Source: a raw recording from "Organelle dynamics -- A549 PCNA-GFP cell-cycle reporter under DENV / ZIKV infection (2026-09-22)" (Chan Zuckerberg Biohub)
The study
Live human lung adenocarcinoma cells (A549), endogenously tagged with PCNA-GFP, were left uninfected or infected with dengue or Zika virus (both MOI 5), and imaged in 3D on the mantis label-free and light-sheet microscope. The collection covers 28 fields per condition, one well each, to record cell-cycle state and cell morphology during infection; 70,000 cells were seeded per well.

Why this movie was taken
It is one of the dengue fields (well C3), not chosen for what it shows and possibly uneventful. Left: PCNA-GFP fluorescence (white), a reporter of DNA replication foci in S phase. Right: label-free phase of the same field, one plane. 91 frames, 30 min apart, from 3 h to 48 h after infection; virus was added before filming began. 0.227 µm per pixel. No channel reports which cells are infected. The fluorescence is a projection that may not span the cells' whole depth, shown with gamma 0.55 and fixed contrast; the brightest parts can saturate. Bleaching, drift and focus are not corrected. Fields of one well can overlap, so they are not independent replicates.

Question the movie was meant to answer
How do the PCNA signal and its pattern in nuclei, and the shape, number and behaviour of the cells, vary over time in a dengue-exposed well, if at all?

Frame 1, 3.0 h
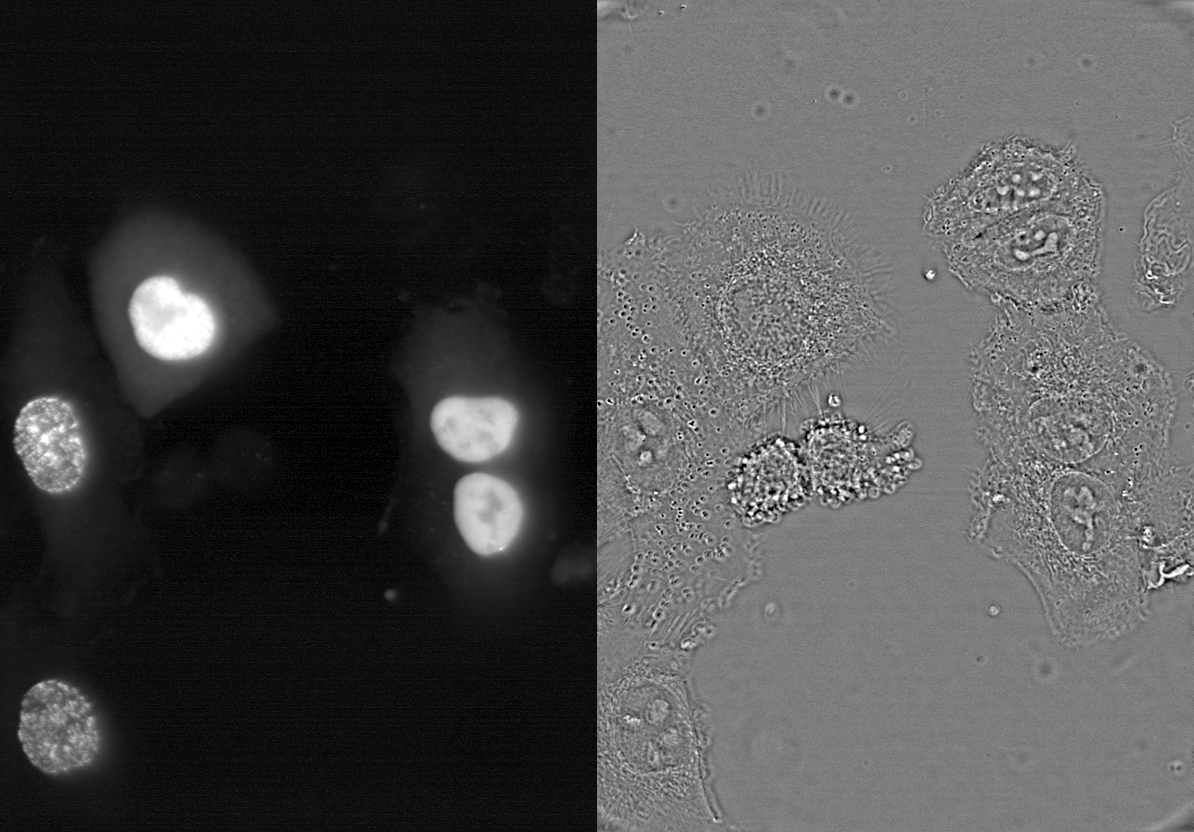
These are A549 lung epithelial cells, whose PCNA-GFP follows the sliding clamp that holds DNA polymerase on its template. In G1 and G2, PCNA is spread through the nucleoplasm. In S phase it gathers at replication sites, typically as many fine foci early and fewer, larger ones late. Dengue is an RNA virus that replicates on ER membranes in the cytoplasm, so any effect on this nuclear cycle would be indirect, through stress, arrest or death. At 3 h, entry and first translation are probably under way, but nothing here shows which cells are infected.

The cells are at different cycle stages. Two neighbours on one side are replicating DNA, their nuclei filled with PCNA foci. Two touching cells opposite hold smooth PCNA that spares the nucleoli, fitting G1 or G2; one keeps a couple of bright peripheral spots, perhaps clamps left over from late S. The brightest nucleus is saturated, so its stage is unreadable.

A pair with clear nucleoli in phase has almost no PCNA signal, probably because they are untagged or express little. Most cells are flat and spread, but two touching, nearly PCNA-negative cells are compact and covered in granular blebs. They may be daughters of a fresh division, which bleb as they respread, or dying cells; one frame cannot decide.

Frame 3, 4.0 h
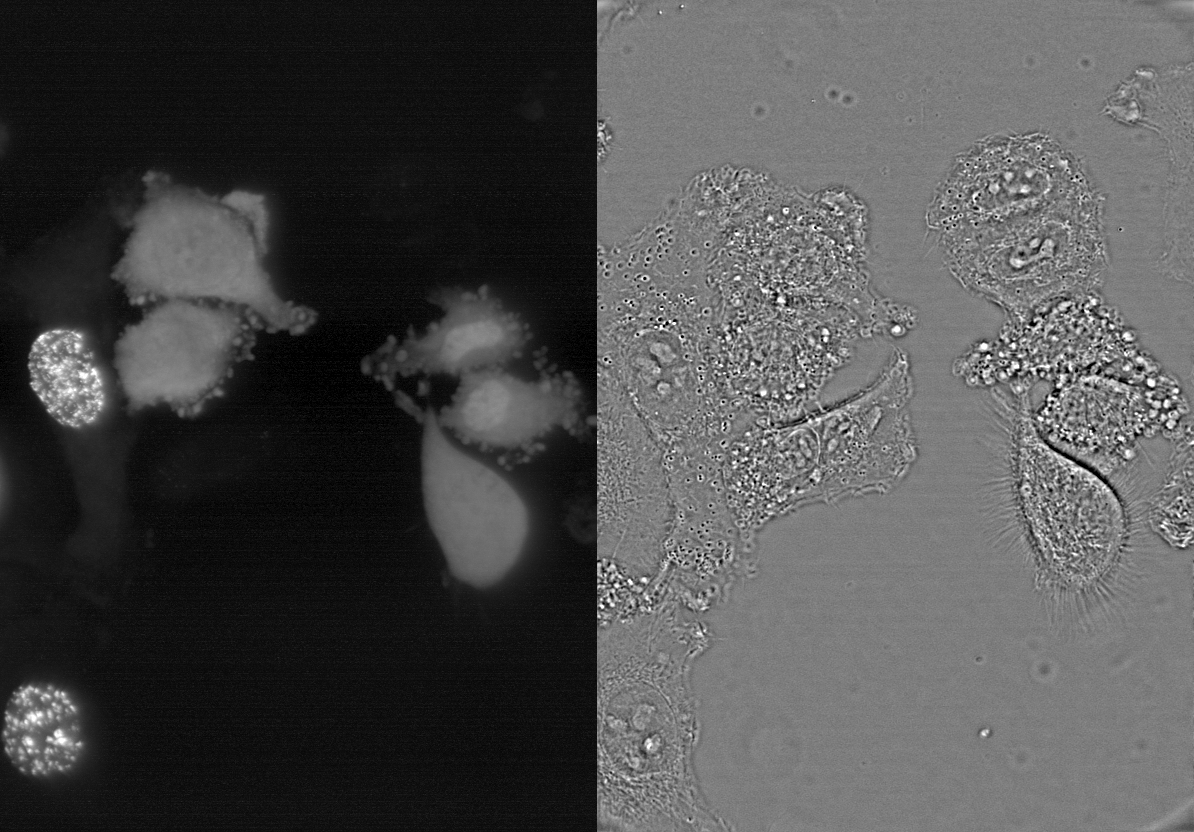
Three PCNA-bright cells enter or complete mitosis within the hour, so the machinery of division is working here at 4 h. The formerly brightest cell reaches anaphase by 3.5 h: PCNA fills its elongated body, with faint dark bands probably marking the separating chromosomes. By 4.0 h it is two blebbing daughters, with PCNA still throughout each cell. One of the touching pair rounds up and divides; its daughters already concentrate PCNA centrally, fitting import into rebuilt nuclei. Its neighbour, the one with the rim spots, has now lost its nuclear outline and retracted, trailing retraction fibres, so its envelope has probably just broken down. That places it in G2 at 3 h.

The compact, granular pair has spread flat and shows nucleoli; they were probably fresh daughters, blebbing as these do now.

The two S-phase nuclei keep replicating, their foci brighter and more distinct. Nothing here points to dengue.

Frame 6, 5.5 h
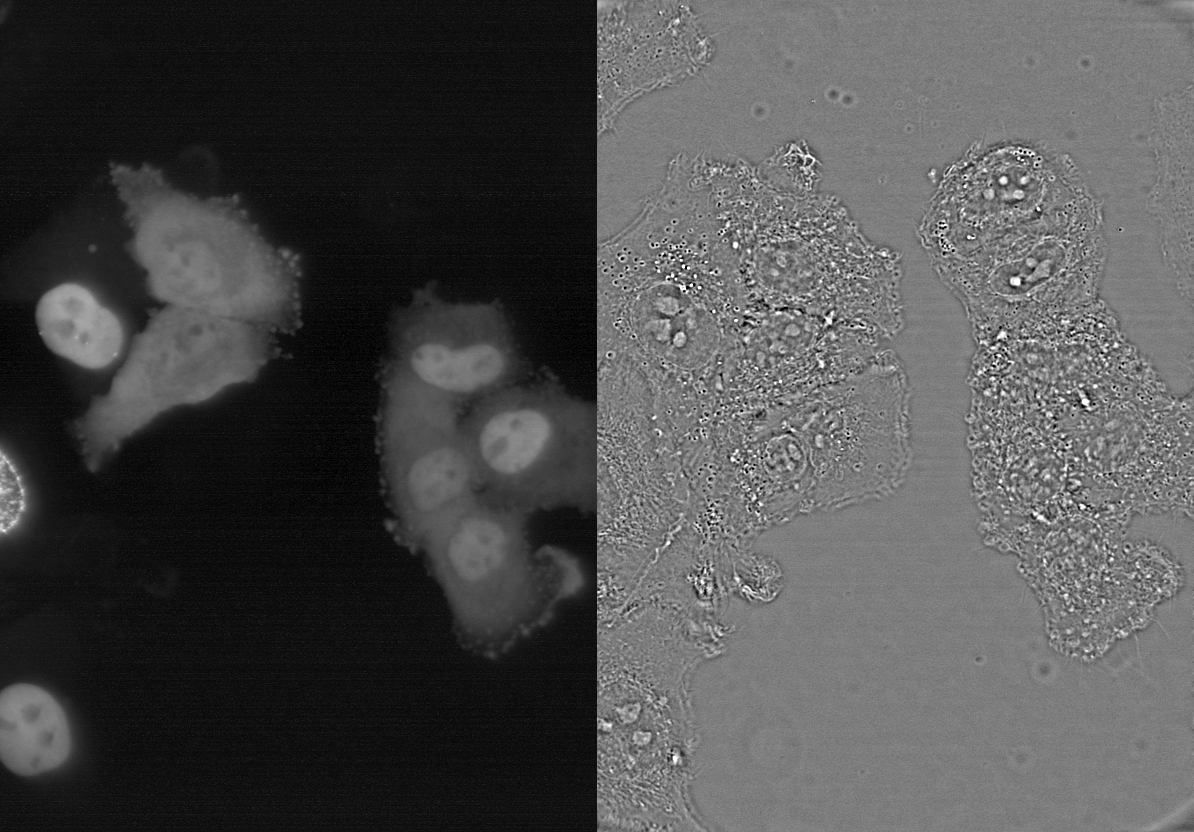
Both replicating nuclei finish S phase and enter G2. In one, the foci vanish between 4.0 and 4.5 h; in the other they thin out, then disperse between 5.0 and 5.5 h, leaving a few tiny spots at the rim. PCNA now fills both nuclei smoothly, sparing the nucleoli, as expected when the clamps are unloaded after the last origins finish. A third nucleus at the field edge is still replicating.

The retracted cell had indeed lost its envelope: by 4.5 h it has split into two rounded daughters, and by 5.0 h both concentrate PCNA in new nuclei and flatten. The daughters beside them do the same, one with a kidney-shaped nucleus.

The first pair of daughters lags. Phase shows their nuclei and nucleoli, yet two hours after anaphase PCNA is barely enriched in one nucleus and not in the other. Slow import, a leaky envelope or excess tagged protein could explain this; a single sister pair gives no reason to blame dengue.

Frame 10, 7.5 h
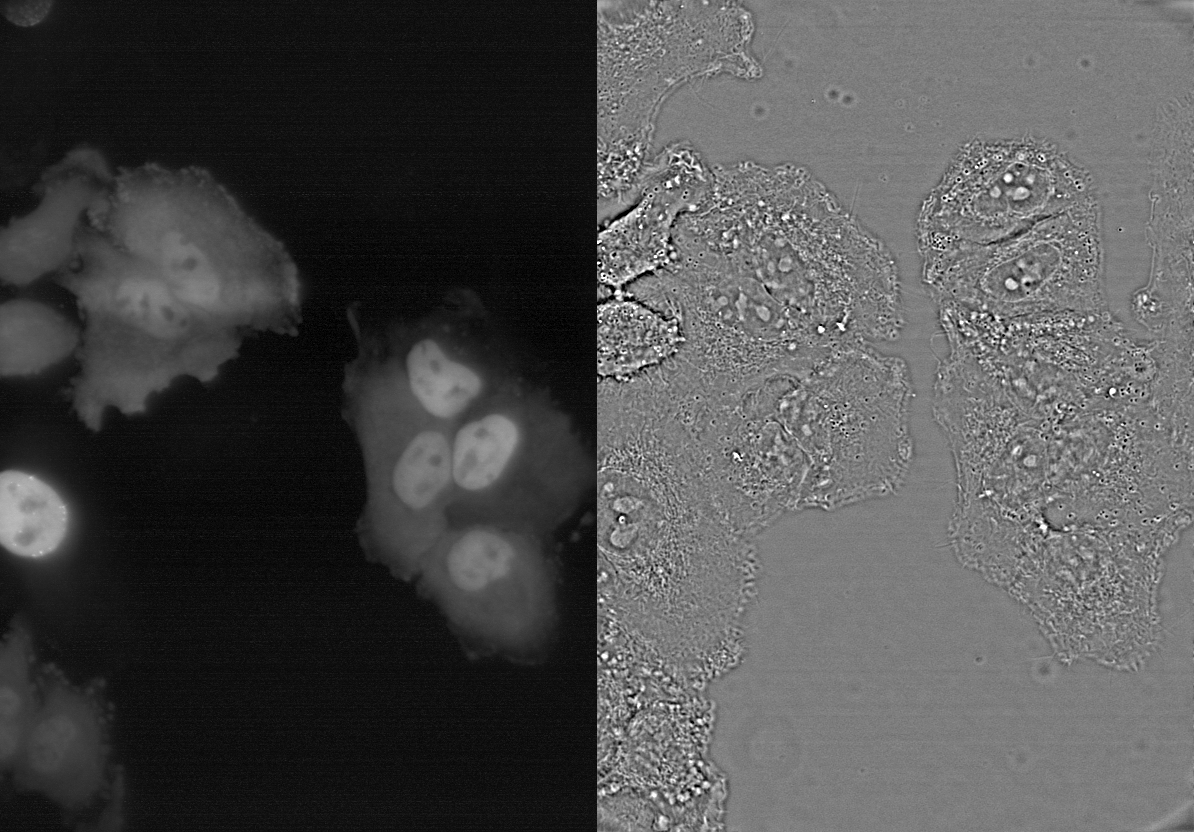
Both cells that finished replicating earlier go through mitosis. Each still holds smooth nuclear PCNA at 6.5 h; by 7.0 h each is round on retraction fibres with its envelope gone and PCNA diluted through the cell, and by 7.5 h each has become two daughters. They divide only about 1.5 to 3 h after their foci dispersed, a brief G2 with no sign of a checkpoint delay. One kept tiny PCNA spots at its rim until just before mitosis, like the G2 cell at 3 h. One new pair already shows faint nuclear PCNA; the other does not yet.

The nucleus at the field edge finishes S phase. Its foci grow coarser and brighter until 7.0 h, then disperse by 7.5 h, leaving a few rim spots.

The lagging daughters have now enriched PCNA modestly in both nuclei, which favours slow import over a lasting envelope defect. Division and replication continue normally, though infection of these cells remains unknown.

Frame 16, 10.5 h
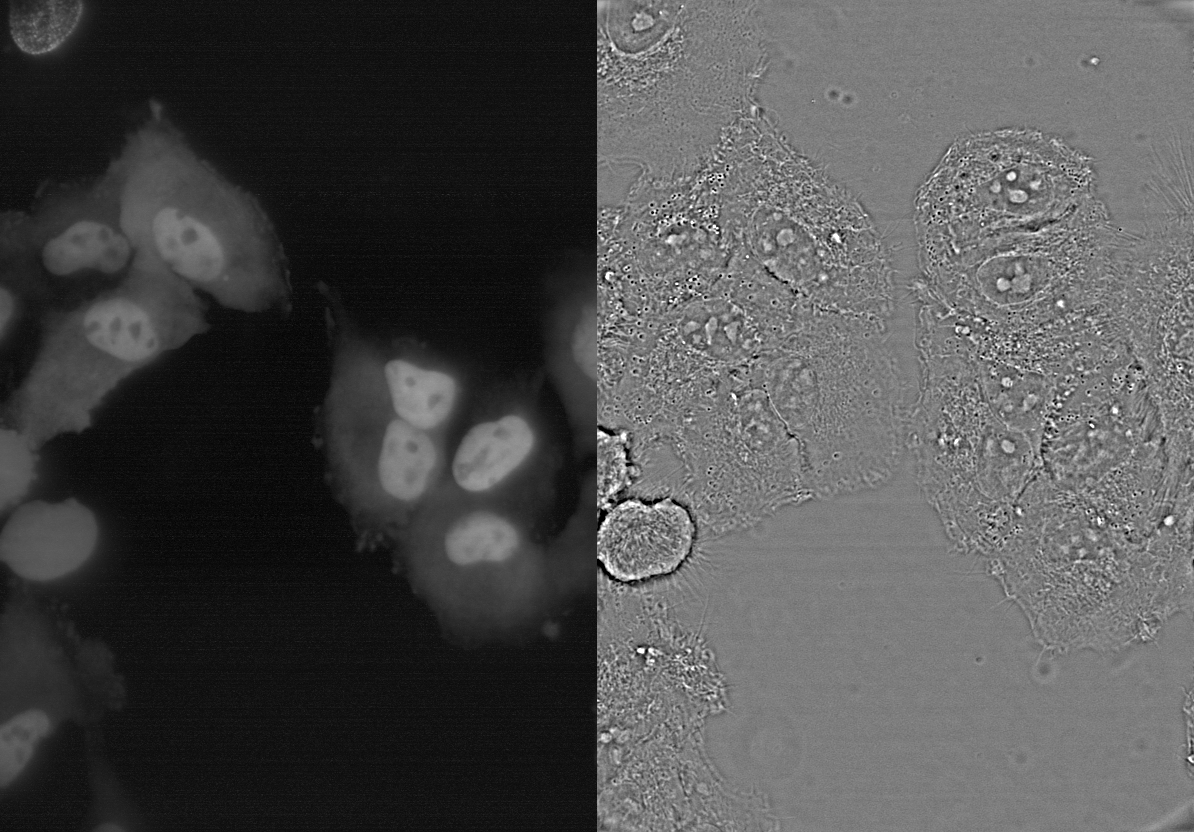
The cell at the field edge completes the same course as its neighbours. The last PCNA spots at its rim fade by about 8.5 h, its nucleus stays smooth through 9.5 h, and by 10.0 h the envelope is gone and PCNA fills a rounded cell. By 10.5 h two rounded daughters sit on retraction fibres, still without nuclear PCNA. Its G2 lasted about 2 to 2.5 h, again with no sign of arrest.

The daughters of the 7.0 to 7.5 h divisions flatten, and those still in view rebuild smooth, PCNA-enriched nuclei. The lagging pair keeps concentrating PCNA until both nuclei stand out with clear nucleoli. This further supports slow import, although much PCNA remains in their cytoplasm. The older daughters show no foci about six hours after division, fitting G1.

A dim nucleus at the top edge carries many fine foci, so it is in S phase, probably early. Cells are still dividing and replicating with no visible dengue effect; none can be called infected.

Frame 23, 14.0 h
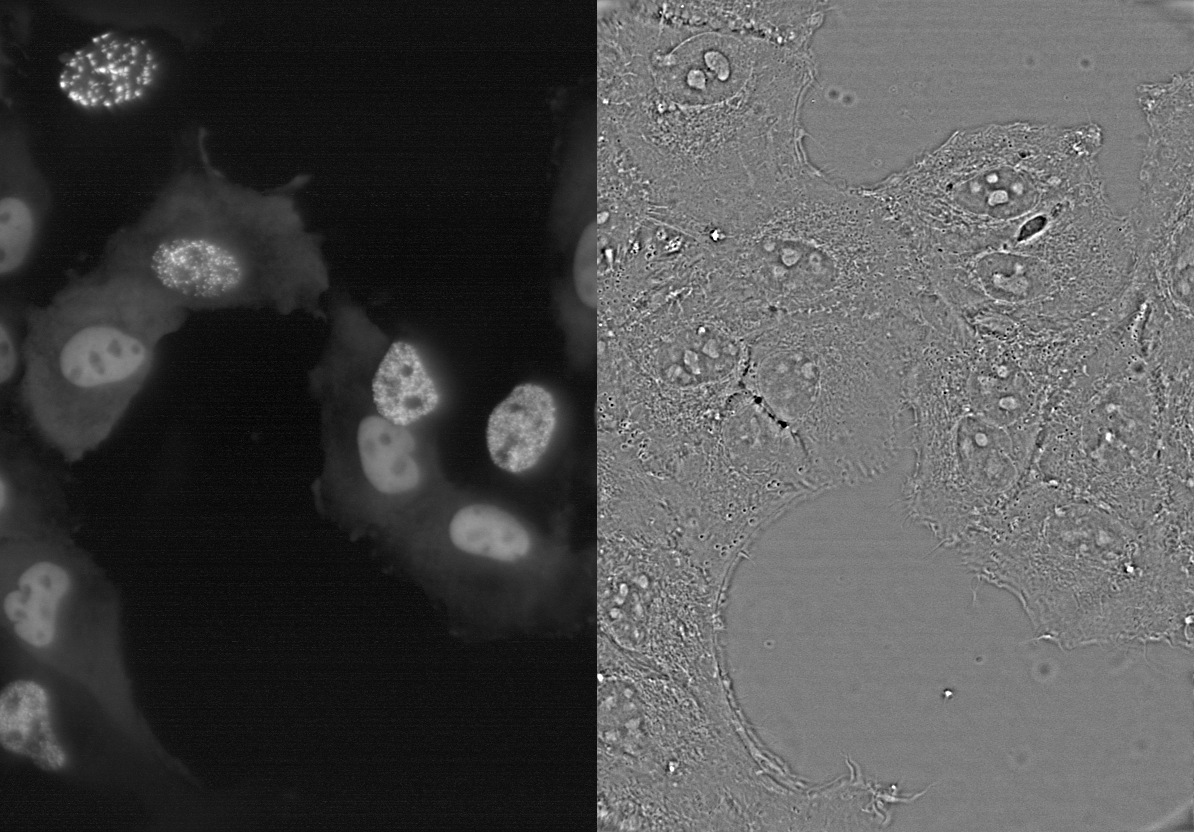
Several cells now pass from G1 into S phase, the step where a stressed cell might be expected to hold back. In the cluster of older daughters, one nucleus loads PCNA onto replication sites by 11.5 h and another by 12.0 h, about 7 h after their divisions. Both then fill with dense fine foci, fitting early S, which confirms that their smooth PCNA at 10.5 h was G1. Their two companions remain smooth, so G1 length varies even among cells born within an hour.

Across the gap, a cell with much cytoplasmic PCNA, probably one of the lagging daughters, switches from smooth to punctate between 13.5 and 14.0 h. Its slow import evidently did not prevent replication, though its probable sister has not started.

Division also continues: a cropped cell at the edge beside the cluster rounds up with PCNA spread through it at 11.0 h, and a blebbing daughter is respreading there by 11.5 to 12.0 h. The nucleus at the top edge moves from fine to fewer, larger foci, supporting its earlier placement in early S. The daughter of the 10.0 h mitosis still in view flattens and rebuilds a lobed nucleus. Nothing suggests dengue-induced arrest.

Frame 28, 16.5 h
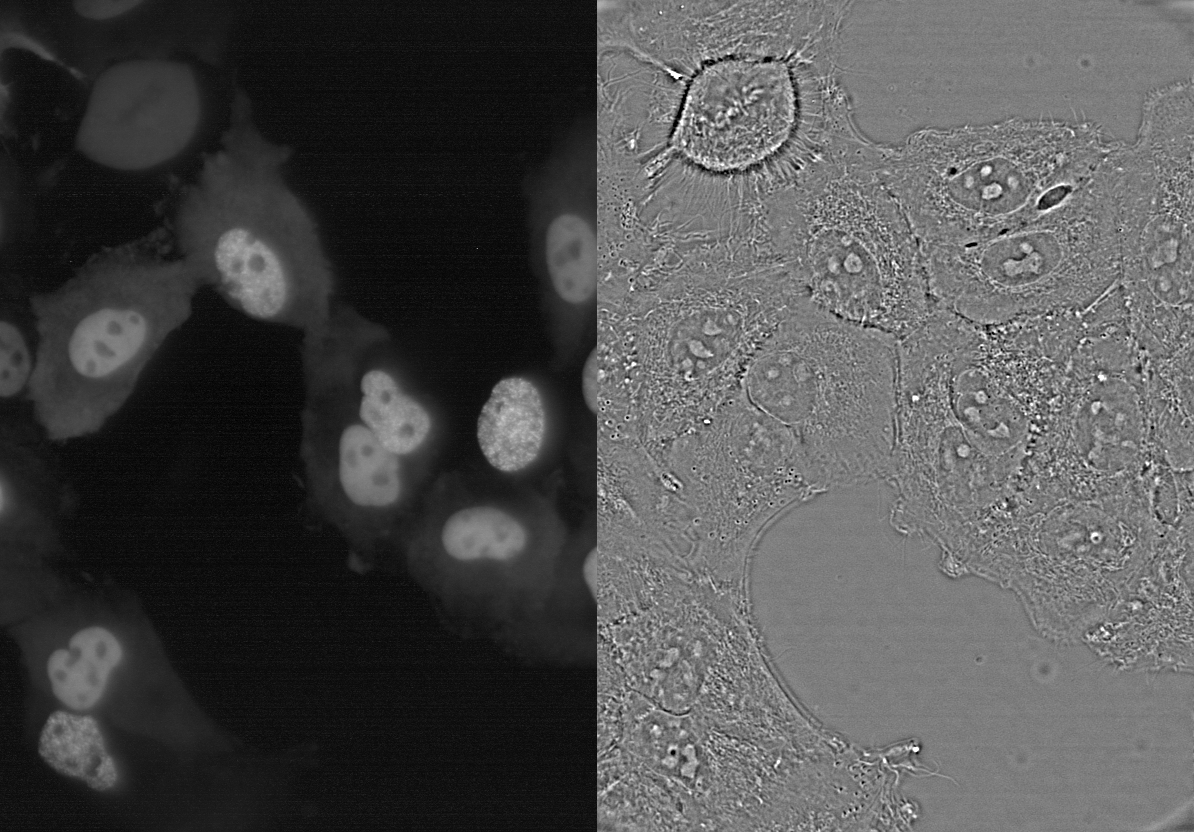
The cell at the top edge ends S phase and goes on to mitosis. Its large late-S foci disperse between 14.0 and 14.5 h, apart from a trace at the rim. PCNA stays smooth through 16.0 h, and by 16.5 h the envelope is gone, PCNA is diluted through a rounded cell, and phase shows retraction fibres and a central band that is probably condensed chromosomes. Its G2 lasted about 2 h, like that of the earlier cells, so this cell met no obvious checkpoint on the way into division.

The probable lagging daughter keeps replicating, its discrete foci merging into a finer, denser texture from 15.5 h. The upper nucleus of the touching pair softens similarly; both probably have more active sites than the optics can separate, though focus may contribute. Two other nuclei remain finely punctate.

The lagging cell's probable sister is still smooth, as are the cluster's two companions about 12 h after division. That fits a long G1, but could also be a stall.

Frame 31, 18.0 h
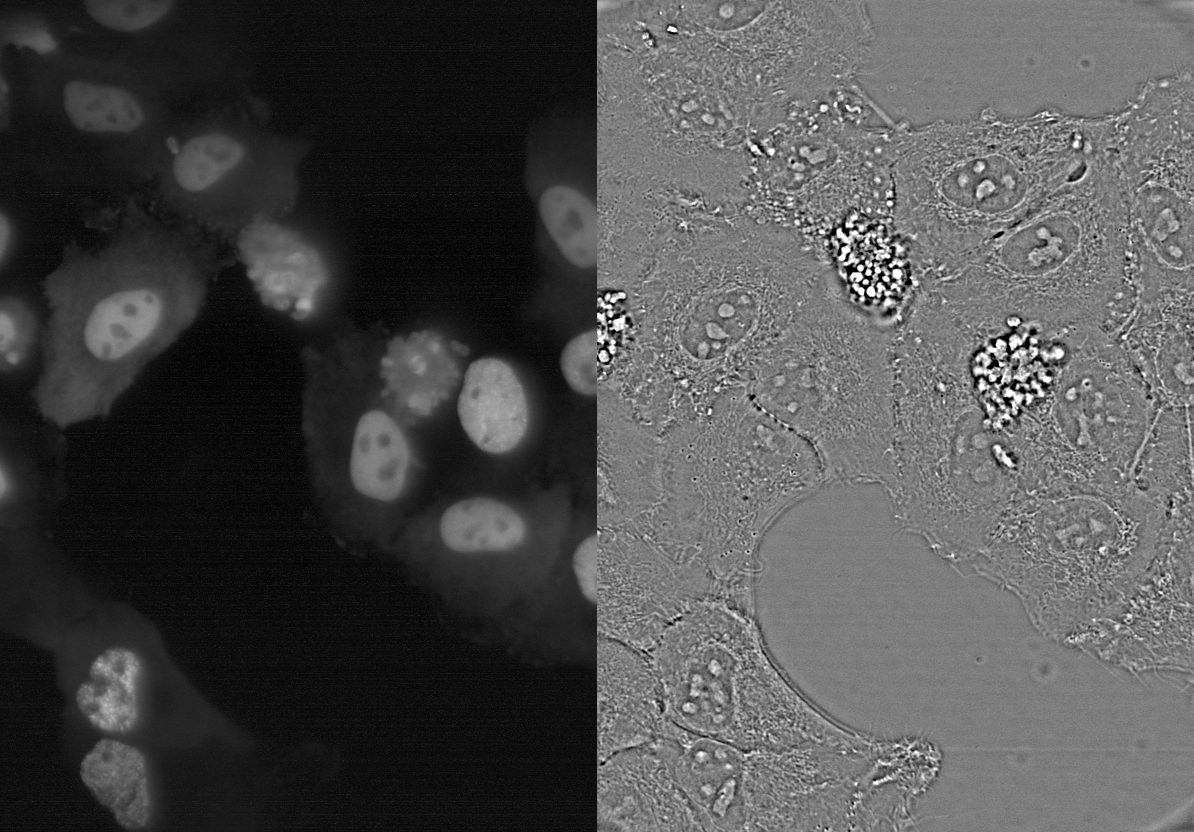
Three cells begin dying within the same half hour, the first clear deaths in this field. By 17.5 h the replicating probable laggard, the upper nucleus of the central touching pair and an edge cell with smooth PCNA have rounded into dense clusters of blebs, fitting apoptosis. In the first two, PCNA foci are still distinct at 17.0 h. By 17.5 h each nucleus has shrunk into a bright mass, and by 18.0 h PCNA has spread through the blebbed body, probably because the nuclear envelope has failed. Mitosis would not first compact PCNA this way. The near-synchrony suggests a shared trigger; dengue is plausible, but so are light stress and chance, and no infection marker is available.

Elsewhere the cycle continues, though not evenly. The cluster's other replicating nucleus loses its fine foci abruptly between 16.5 and 17.0 h, only about 5.5 h after they appeared and without passing through coarse late foci. It may have stopped replicating early, or its sites may have left the imaged depth. The 16.5 h mitosis yields two daughters that already hold nuclear PCNA by 17.5 h. The upper nucleus of the lower pair enters S phase at 17.5 h, its foci brightening by 18.0 h. The cluster's smooth companions still show no foci.

